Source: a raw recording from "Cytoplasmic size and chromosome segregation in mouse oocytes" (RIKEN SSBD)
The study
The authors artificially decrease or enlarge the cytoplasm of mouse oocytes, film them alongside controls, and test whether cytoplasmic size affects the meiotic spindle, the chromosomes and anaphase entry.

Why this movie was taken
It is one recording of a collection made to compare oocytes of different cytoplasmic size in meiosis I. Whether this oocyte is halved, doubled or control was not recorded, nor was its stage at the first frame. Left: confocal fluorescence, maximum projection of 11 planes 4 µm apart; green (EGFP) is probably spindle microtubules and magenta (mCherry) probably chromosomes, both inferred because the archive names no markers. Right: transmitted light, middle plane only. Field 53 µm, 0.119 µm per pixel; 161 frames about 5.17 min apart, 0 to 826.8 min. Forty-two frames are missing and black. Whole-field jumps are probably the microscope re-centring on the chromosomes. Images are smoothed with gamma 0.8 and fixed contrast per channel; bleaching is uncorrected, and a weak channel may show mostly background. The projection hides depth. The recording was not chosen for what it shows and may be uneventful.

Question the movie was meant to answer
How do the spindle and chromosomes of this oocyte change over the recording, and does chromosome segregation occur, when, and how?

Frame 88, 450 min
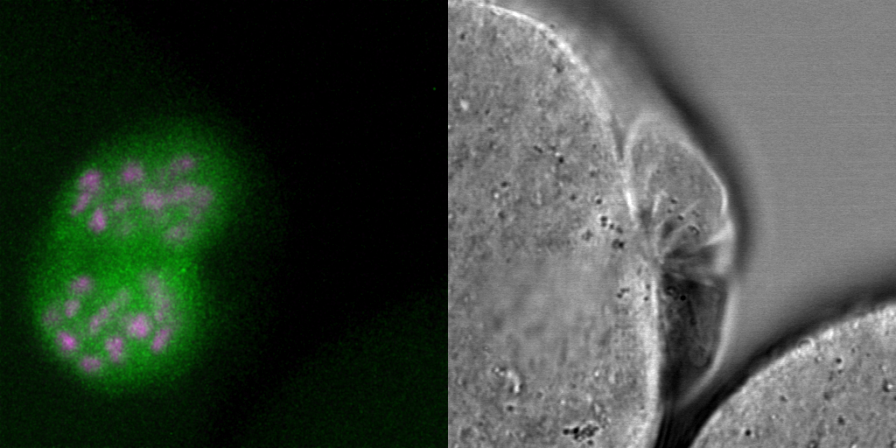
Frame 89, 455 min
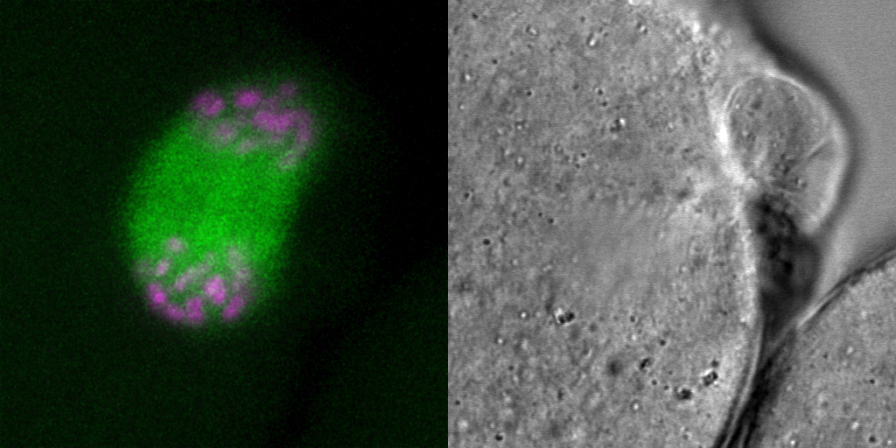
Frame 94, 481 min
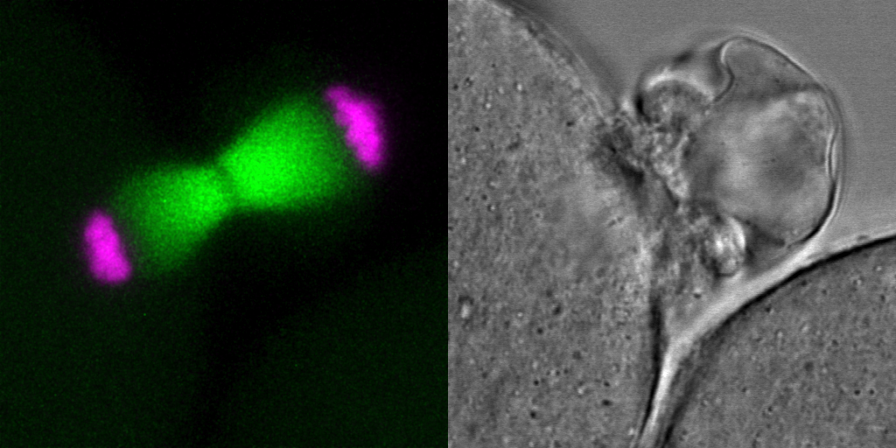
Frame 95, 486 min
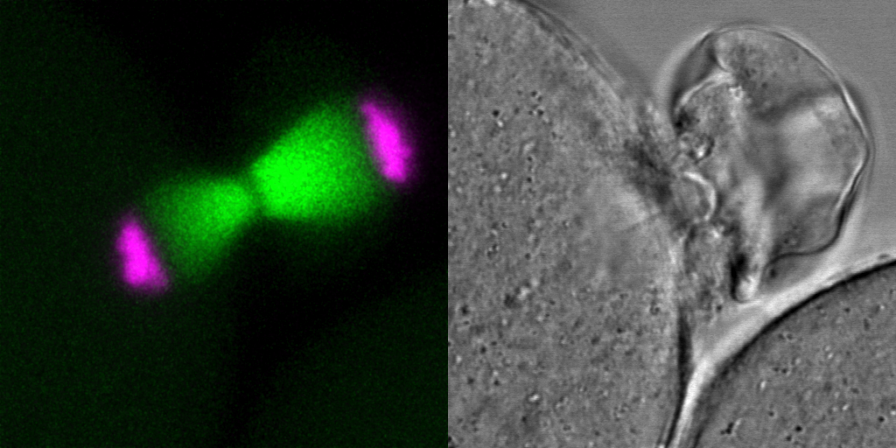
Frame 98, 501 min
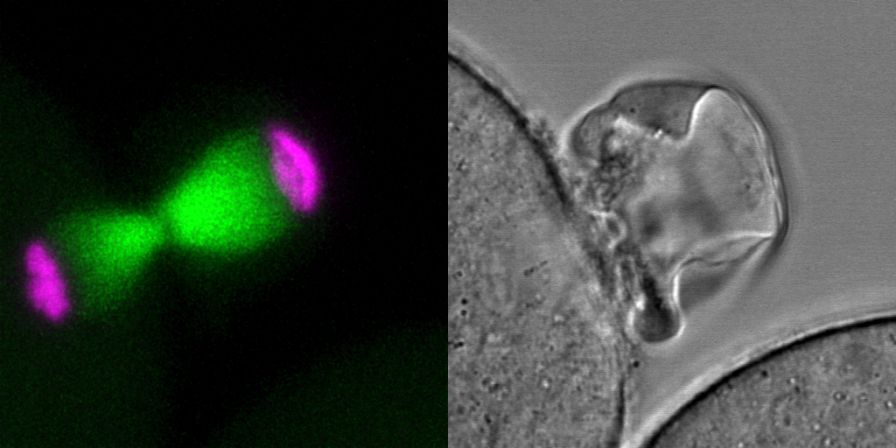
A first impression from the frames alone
Anaphase I begins with the spindle beside the cortex and a two-part outpocket, then the spindle turns into one protrusion. Seen: at 450 min the chromosome sets separate along an axis nearly parallel to the nearby cortex. The outpocket lies along the flank of the spindle, not over a pole. It has two parts: a clear folded lobe level with the upper set and a darker lobe level with the lower set. At 455 min the upper lobe is a smooth dome and the lower is a dark wedge. At 481 min one protrusion holds one set and the spindle crosses the cortex. Established: mouse meiosis I spindles usually reach the cortex pole-first, whereas a parallel spindle with paired bulges and later rotation is the known pattern of anaphase II. Inference: each set may locally drive its own protrusion, with one winning and pulling the spindle round, so this first division may use the second division's symmetry-breaking route. The earlier notes treat the outpocket as a single body.

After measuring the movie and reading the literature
First egg division begins sideways with two bulges
In two of the three mouse egg divisions recorded here, one clearly and one less so, the chromosomes began to separate side-on to the cell edge beside a two-part bulge, and the spindle was later end-on with one chromosome set in the polar body, a sequence usually described for the egg's second division.

Two tests this finding needs could not be run: the 3D spindle angle, because only a maximum projection of fluorescence and one transmitted plane exist, and the cause of the bulges, because no cortical marker was imaged.

The first polar body is usually pictured forming end-on. The second division starts differently: a spindle along the cortex, two bulges over the two sets, a cleft at the midzone, then a turn (PMC8448345; PMC3179692). The first reader proposed that this first division looked like the second. In 2D it does. At 450 min the sets separate 9-19 degrees from the cortex, at 455 min 21-30 degrees, and by 481 min the spindle has turned 55 degrees in the image and stands at 68-89 degrees, with one set outside. The outpocket flanks the spindle in two parts that meet level with a notch in the spindle's outline. The dark part is greener than a glare control predicts, so it is probably cytoplasm. The four frames of the turn are missing.

L5 repeats it more clearly: 0-15 degrees before anaphase, 4-7 degrees as the sets part, two lobes with a sharp cleft, then about 81-83 degrees. L28 divides pole-first. L27 never divides. The count is 2 of 3 divisions, of unknown cytoplasmic size.

Several results go against the strong reading. In the main movie the chromosome plate's normal lies 43-66 degrees from the cortex before anaphase, although the spindle's long axis lies at 11-30 degrees. Part of the upper set (14%, then 27%) already overlaps the lobe in projection, so the bulge cannot be said to come first. L28, with a perpendicular spindle, has a second small body beside its polar body, so two bulges are not specific to a side-on start. Tilt limits reach 48 degrees in the main movie. Projection could therefore make the main spindle look more side-on than it was; L5, with its edge-on plate, is much less open to this.

What is seen is a side-on start, a two-part outpocket and a near-perpendicular end. One lobe per set, competition and pulling are inferred. A single outpocket cleft by the furrow, or actin pushing after one pole anchors, fits almost as well, and first polar bodies can form without functional Cdc42 (PMC3690527).

The nearest paper, PMC6168559, already describes non-perpendicular anaphase I spindles, one-sided furrowing and asymmetric division after one pole anchors, and cites an earlier parallel spindle that turns. What remains new is the two-part outpocket in meiosis I. The source paper could not be opened; its abstract is silent. A new case of a known kind.

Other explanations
1. Dark part is an out-of-focus fold or the gap beside the neighbour: about 10%. Against: sharp edge, granules, green above the glare control, and two lobes in L5 with no neighbour touching. For: it adjoins the neighbour and the projection can add signal.
2. One outpocket cleft by the midzone furrow, or ordinary blebbing, rather than one protrusion per set: about 40%, overlapping the best explanation. For: the notch lies at the midzone; L28 shows a second small body without a side-on spindle. Not separable without cortical markers.
3. One pole already faced cortex above or below the plane: about 20% for the main movie, 10% for L5. For: main plate normal 43-66 deg from the cortex, upper set overlapping the lobe, tilt limit 35-48 deg. Against: set separation is close to L5 at first (15.1 and 16.2 um); L5 has an edge-on plate.
4. Spindle turned by actin pushing after one pole anchors (PMC6168559): about 40%, not exclusive.
5. Whole-cell rolling or re-centring: under 5%; the spindle turned relative to the local cortex.

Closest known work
Nearest: PMC6168559 (passages opened), untreated mouse meiosis I. Same: non-perpendicular spindles near the cortex at anaphase I (midzone 7.1 um from cortex, n=14), one-sided furrow at the near cortex, and, when one pole anchors after anaphase onset, migration, protrusion and asymmetric division (n=13, Fig. 8f). Protrusion first appears in anaphase. It cites Elbaz 2010 (not found; not opened) for a parallel meiosis I spindle that turns 90 deg. Differs: in the passages read, two empty protrusions are described only for meiosis II. Left as new: a two-part outpocket flanking a side-on anaphase I spindle, in 2 recordings.
PMC8448345 (opened): meiosis II; two protrusions, central invagination, turning, loss of one protrusion.
PMC3179692 (opened): meiosis II; cap protrusion plus unilateral furrow turns the spindle.
PMC3690527 (opened): Cdc42-GTP over one homolog set in anaphase I, two protrusions in anaphase II; first polar body can form without Cdc42.
PMC7341875 (opened): anaphase I spindle speed; only spindles in the horizontal plane analysed.

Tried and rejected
Dropped after checking: 'paired lobes accompany side-on spindles only' (second body in L28); 'lobes appear before either pole enters' (14-27% of the upper set beyond the edge in the main movie); 'tilt 30-45 deg in every movie' (limits reach 48 deg in main and 71 deg in L28).
Circle fit at frames 94 and 98: captured by the polar body; the neck chord is hand-chosen and gives 64 deg at frame 98.
Not runnable: true 3D angle (projection only); retraction of the losing lobe (frames 90-93 and L5 frame 96 missing); cortical markers; link to cytoplasmic size (condition unrecorded).

